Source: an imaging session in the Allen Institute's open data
# Serotonin axons in motor cortex rise with licking and quieten after water comes

A thirsty mouse watches a water spout creep towards its mouth. Over those few seconds, the serotonin axons in its motor cortex grow steadily more active, and they peak as the water arrives. On average this looks like a textbook signal of reward expectation.

Single trials tell another story. The axons became active when the mouse licked or otherwise moved, and stayed active while it licked at a spout that had nothing to give yet. When the mouse simply waited, there was no build-up. Once water came, the axons subsided while the tongue was still working, and a group of cortical neurons lying among them gave a brief, orderly response.

All of this comes from 21 minutes in one mouse. The task was meant to train a single cortical neuron, but that neuron did not measurably improve. The session therefore shows serotonin input and its cortical target during a wait for a nearly certain reward.

## The system and the experiment

Serotonin reaches the cortex through thin, branching axons from the raphe nuclei of the brainstem. Other work has given raphe neurons several roles. In cats, a subgroup fires strongly during movements of the mouth (Fornal and colleagues, 1996). In freely moving mice, most fire steadily while the animal waits for sugar water and then burst on receiving it (Li and colleagues, 2016). In head-fixed mice, unexpected reward excited only 11 of 29 identified serotonin neurons, and weakly (Cohen, Amoroso and Uchida, 2015). Recordings made in the raphe leave open which of these messages a particular patch of cortex receives.

Here the axons and their cortical neighbours were watched together, 172 micrometres deep in layer 2/3 of primary motor cortex, in a head-fixed male mouse nearly eight months old. Serotonin neurons carried a green calcium indicator targeted to their axons, delivered by an injection whose coordinates point to the dorsal raphe. Cortical neurons, presumably mostly excitatory, carried a red one. Both indicators brighten with activity. The field, half a millimetre wide, yielded 177 neurons and 36 short stretches of axon. Several stretches may belong to one parent cell, and their calcium is only an indirect guide to serotonin release.

The task was a brain-computer interface. After a tone, the brightness of one chosen neuron drove a motorised spout towards the mouth. If the spout arrived within ten seconds, the next lick released water. The mouse earned water on 118 of 120 trials. On 83% of trials it also touched the spout with its tongue before it had arrived. These premature, dry licks make it possible to separate licking from drinking. Licks that missed the spout went unrecorded.

Percentage changes below refer to brightness above the local background. For the axons, "rest" means moments at least 1.5 seconds after a lick and 3.5 seconds after water.

## The axons switch on with licking

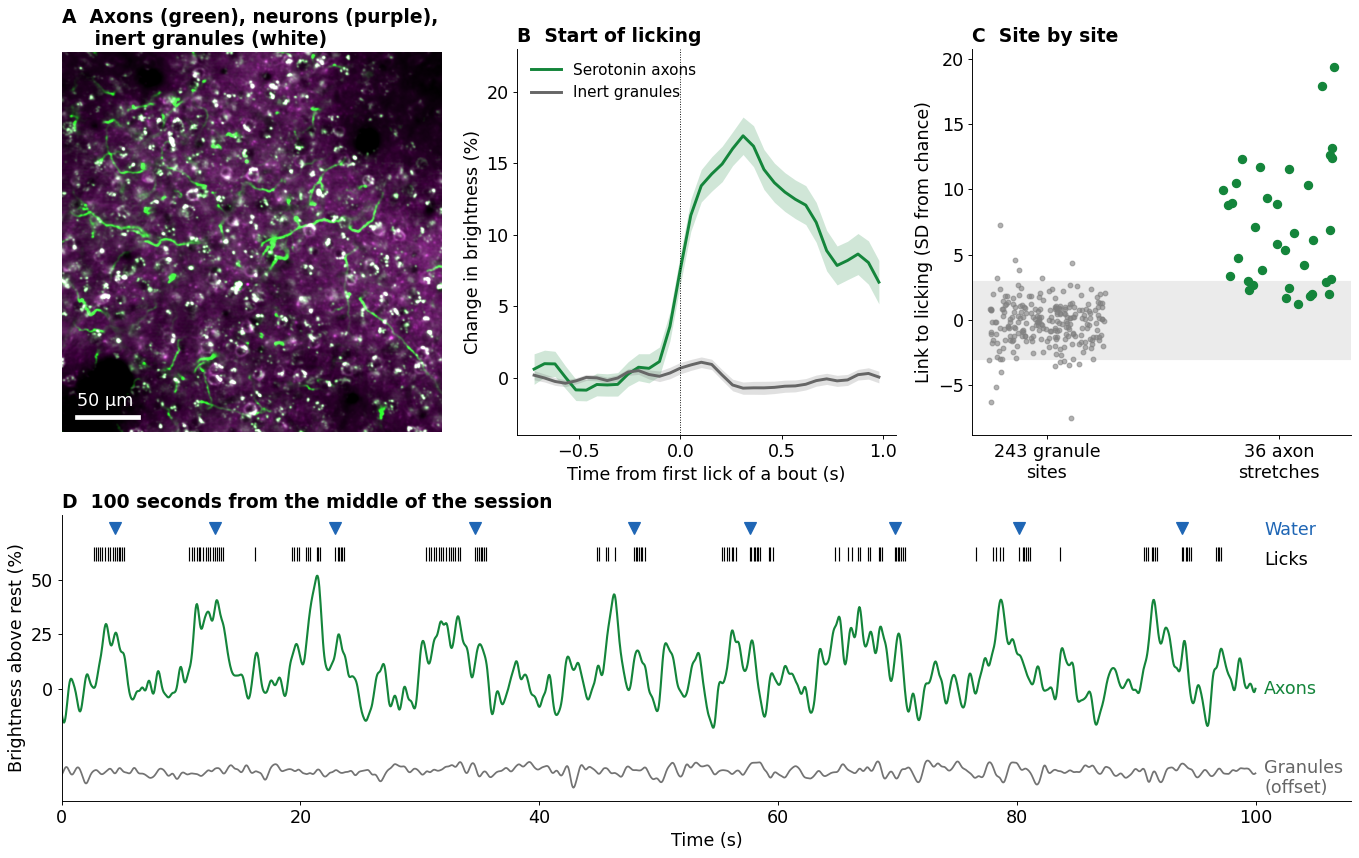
When a bout of licking began, the axons brightened by 14% (95% confidence interval 13 to 16%, 152 bouts). They were halfway up at about the moment the tongue first touched the spout, and peaked 0.3 seconds later (panel B; shading in the figures shows standard errors). The start tone had no clear effect, about 1%.

The response was widespread but uneven. All 36 stretches tended to brighten with licking, and 26 did so clearly beyond chance (panel C). The two clearest more than doubled in brightness, while one long, bright fibre barely responded. Those two, 170 micrometres apart, rose and fell together with a correlation of 0.52. Either a few axons branch across the whole field, or several raphe neurons share a common drive.

Licking also shifts the brain, here by about a micrometre, which could move a thin axon into better focus. The tissue offers a control: it is dotted with small fluorescent granules, probably age pigment, which move with the brain but should not respond to activity. They changed by −0.3% on average, and their individual changes went both ways, with 115 of 243 brightening. The axons also lagged the brain's sideways movement, reaching half their peak about 0.1 seconds later, as expected of a calcium signal.

Even so, brain movement predicted the axons better than tongue contacts did, explaining 39% of their fluctuation in held-out trials against 26%. On 50 occasions when the brain shifted without the tongue touching the spout, the axons still rose by 9%. Some contamination by movement cannot be excluded. The likelier explanation is that brain movement reflects how forcefully the mouse moves its jaw and body, and that the axons follow this vigour. That would fit the mouth-related raphe neurons of the cat. The raphe could be receiving a copy of the motor command, sensation from the mouth, or a burst of arousal that comes with each attempt.

## Waiting alone builds no ramp

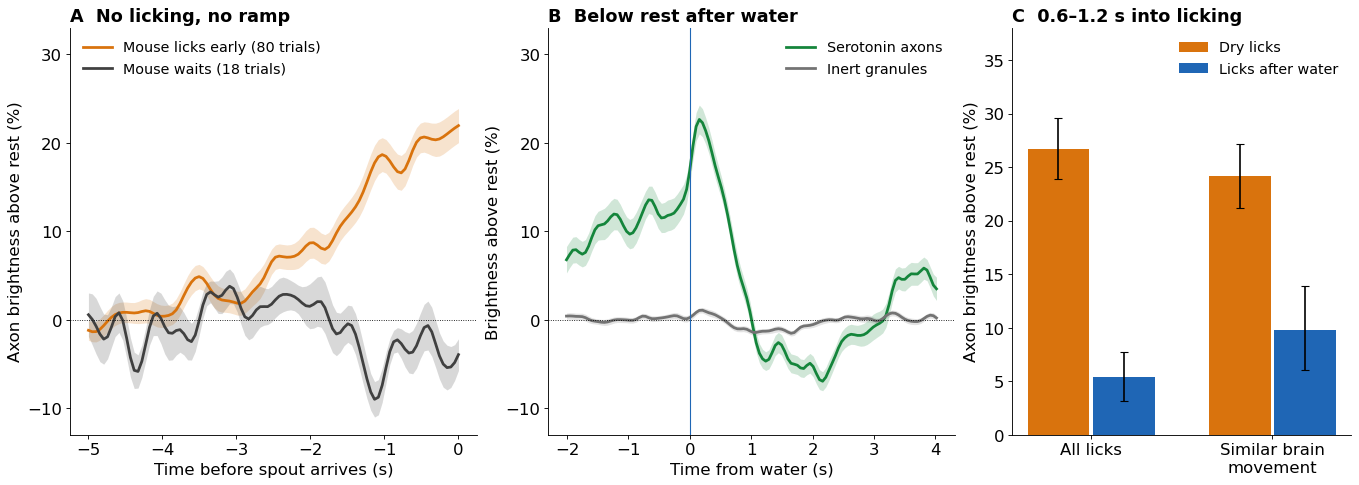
After the first 20 trials the spout took about six seconds to arrive. On 80 of the successful trials that followed, the mouse licked early, and in the last second before arrival the axons stood 20% above rest. On the other 18 it left the spout alone, and the axons stood 3% below rest, within error of no change (panel A).

A mouse that does not lick may have lost interest, and such trials were commoner late in the session. But on 11 of the 18 it collected the water within a second of arrival, and the axons were just as flat on those. Even on trials with early licks, they remained at rest until shortly before the first one.

The average ramp therefore arises mainly because licking becomes more likely as the spout nears. This differs from the raphe recordings of Li and colleagues, where activity during waiting appeared whether or not mice licked. Their mice moved freely and worked for sugar, and their recordings pooled neurons regardless of target. The axons that supply motor cortex may be a more movement-related subset, though one animal cannot establish that.

## The signal falls after water

If the axons reported reward, a lick that brought water should excite them more than a dry one. It did not. Bouts whose first lick released water raised them by 10.5% (53 bouts), and premature dry bouts by 15.4% (63 bouts). The mouse licked nearly twice as fast at the start of the rewarded bouts, 7.4 against 4.0 times a second, but its brain moved less, which was enough to account for the smaller response.

The gap then widened. During licks made 0.6 to 1.2 seconds into a dry bout, the axons were 27% above rest. During licks made the same time after water, they were only 5% above (panel C, with 95% intervals). Among licks with roughly similar brain movement, the difference shrank but remained, at 24% against 10%. Allowing for the whole preceding second of movement left about 8 percentage points, so gentler movement may explain much of the fall, though not all.

From about one to three seconds after water the axons fell below rest, by 4.6% over the middle of that period (panel B). The whole image dimmed slightly then, but against the same background the granules lost only about 1%. The dip appeared in 31 of the 36 stretches and was of similar size throughout the session.

Three observations qualify this picture. Water arriving in the middle of a bout was followed by a brief extra rise of about 4%, although licking sped up at the same moment. One stretch stayed 16% above rest while the others dipped, though a granule beside a blood vessel brightened even more, so this exception is uncertain. Finally, much of "rest" was time spent quietly waiting for the spout. A small, steady waiting signal that water switches off would look just like this dip.

The simplest reading is that the axons are driven by vigorous licking and lose that drive during drinking. A long reach is not required: when the mouse resumed licking about three seconds after water, with the spout still close, they rose again by about 20%. The undershoot could also reflect the known ability of serotonin neurons to inhibit themselves through their own receptors. That is a guess, and it does not readily explain why the signal stayed high during continued dry licking.

## The axons did not grade the controlling neuron

A neuromodulator could teach the cortex by announcing when the chosen neuron had done well. These axons showed no sign of doing so. Their level just after water was unrelated to how quickly the spout had arrived (correlation 0.02 across 98 trials, allowing for licking and time in the session). Nor did it predict the neuron's activity on the next trial (0.03). It did follow how much the mouse had just been licking (about 0.6).

Bursts in the controlling neuron, which push the spout forward, were followed on average by a 5% rise in the axons, about half of it expected from their usual climb during a trip. That rise vanished for the 46 bursts with no lick nearby (−1%, interval −3 to +2%). Good performance alone did not seem to reach the axons.

This is a limited test. With two misses in the whole session, there was little surprise for a teaching signal to report.

## Cortical neurons tell water from a dry spout

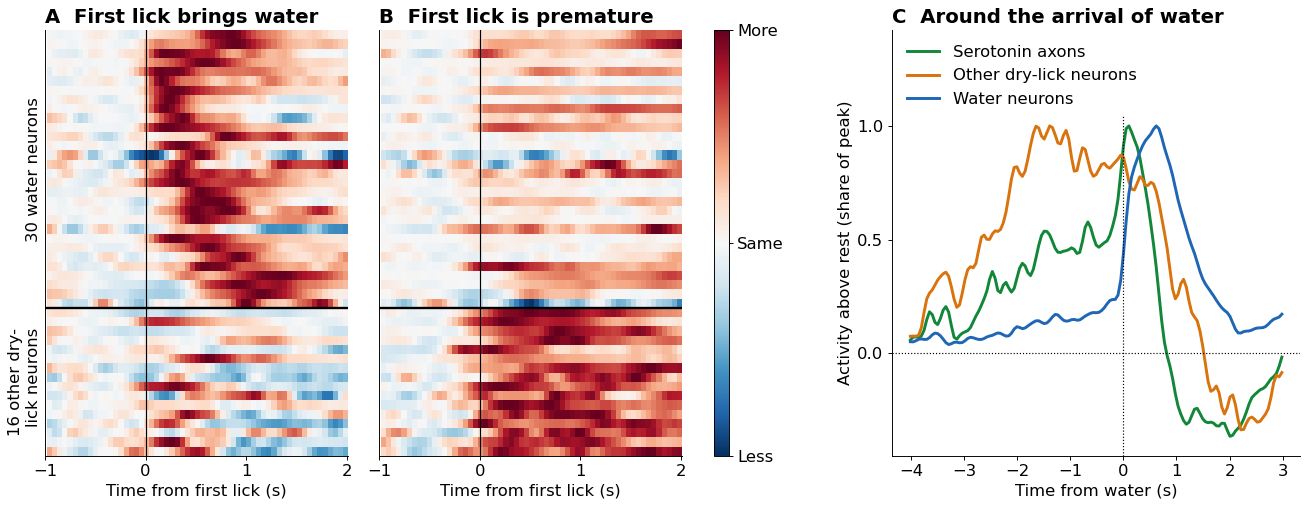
Part of the cortex showed the opposite preference. Water excited 30 of the 177 neurons (17%) and lowered the activity of 10 (6%). Premature dry licking excited 24 (14%), and eight neurons belonged to both excited groups. The tone excited just 12. About 2% of granule sites passed the same tests for water or licking, and the excited counts barely depended on how much background glow was allowed for.

The water neurons brightened by a median of 24% when a bout began with water, and by about 6% when it began prematurely (panels A and B, one neuron per row, each scaled to its own peak). The contrast held when the neurons were picked using separate trials. Licking resumed later, at the close and perhaps still wet spout, raised them by about 12%, so part of their response needs neither fresh water nor the click of the valve. Between 0.2 and 0.4 seconds after the first lick, the population distinguished rewarded from premature bouts with 93% accuracy on held-out bouts, up from 64% just before the lick.

These neurons responded in a repeatable order. Their peaks spread from 0.2 to 1.5 seconds after water, with a median of 0.6 seconds, and the order agreed between alternate trials (rank correlation 0.81). When the mouse went on licking 0.66 seconds longer, the typical peak moved by only about 0.1 seconds, although the later cells shifted somewhat more. The sequence is thus tied mainly to the water's arrival. The group responded on 117 of 118 rewards, about as strongly at the end of the session as at the start, and its members were not clustered in space.

As the water neurons climbed to their joint peak, the axons were already falling (panel C). It is unlikely that serotonin drives this response, since premature licking raised the axons more and moved most of these cells only weakly. More probably they receive news of the water from sensory pathways, or take part in the change from reaching to lapping and swallowing. They need not represent reward value as such.

## A small group of neurons moves with the axons

Apart from their shared responses to the task, the cortical neurons were nearly independent. The average correlation between two of them was 0.007, and the strongest common pattern held only 2% of their fluctuation. Measurement noise in these dim cells pushes both figures down.

Against that background, the dry-lick neurons stood out as partners of the serotonin axons. Their combined activity followed the axons with a correlation of 0.59. After allowing for licks, water, the tone and brain movement, a correlation of 0.26 remained, compared with 0.10 for the neurons excited only by water. Cell by cell, 19 neurons still rose and fell with the axons, and 14 of these were dry-lick neurons. A handful moved in the opposite direction.

These leftover fluctuations of the axons were therefore shared with roughly one neuron in ten, about twice the rate among granule sites, and not with the cortex as a whole. Serotonin might act selectively on those cells, since cortical neurons differ in their serotonin receptors. A common cause is more economical: both the axons and these neurons may follow some aspect of effort, posture or arousal that a lick sensor misses. No pupil or body measurements were available to settle this.

## The controlling neuron succeeded without improving

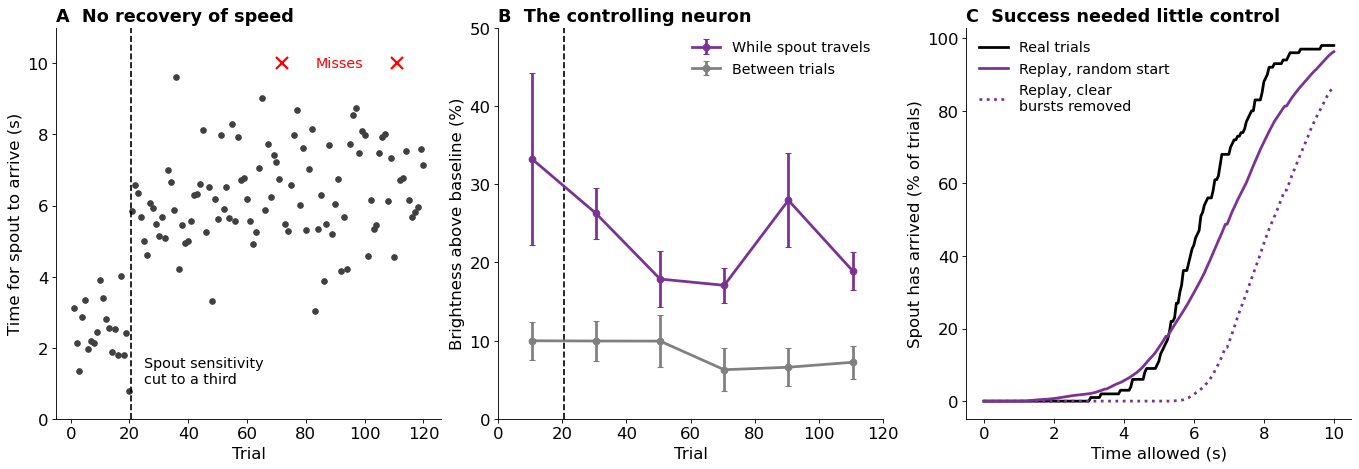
In a larger study of this task, mice typically raised the chosen neuron's activity within tens of trials ("Functional reorganization of motor cortex connectivity during learning", 2026 preprint). This session offered a clear occasion for such learning. At trial 21 the spout's sensitivity to the neuron was cut to a third, and the median trip lengthened from 2.4 to 6.2 seconds (panel A).

Speed never recovered. Trips took about 5.9 seconds in the 25 trials after the change and 7.0 seconds in the last 25, a slowing to which slight fading of the fluorescence may have contributed. The neuron averaged 21% above its baseline during trips in trials 21 to 70, and 23% in trials 71 to 120, a difference well within the noise. A livelier spell around trial 90 did not last (panel B).

The neuron was nevertheless engaged by the task. It responded to the tone, did not respond to the onset of dry licking, and was more active during trips than between them, at 24% against 8% above baseline. Only three neurons showed a stronger preference for the trip. The rules exaggerate that contrast, because a new trial waited for this neuron to fall quiet.

The probable reason it did not improve is that it hardly needed to. The threshold for moving the spout lay below the neuron's usual brightness and was exceeded 71% of the time. In an approximate replay of the harder setting, the neuron's own activity, started at random moments, delivered the spout in time on 96% of attempts, against 98% in reality. With its clear bursts removed, the remaining flicker still succeeded on 87% (panel C). Being active at the right time saved only about 0.8 seconds per trial.

What changed over the session was the licking. The tongue first touched the spout a median of 3.1 seconds after the tone in the 25 trials after the change, and 5.8 seconds after it in the last 25. The mouse may have learned to wait, or simply grown less thirsty.

## What this suggests

In this patch of motor cortex, serotonin axons stayed active while the mouse was trying for water that it did not yet have. Success was marked by a separate, local sequence of neurons, during which the serotonin signal fell away.

One guess is that serotonin here supports persistence in an action that has not yet paid off. A plainer one is that it scales with the vigour of mouth and body movement, whatever the goal. Withholding water from an arrived spout, giving water unannounced and tracking the jaw and tongue would help to separate the two. Under either reading, serotonin activity that rises before a reward need not be a prediction of it. Here the rise appeared only when the animal acted.

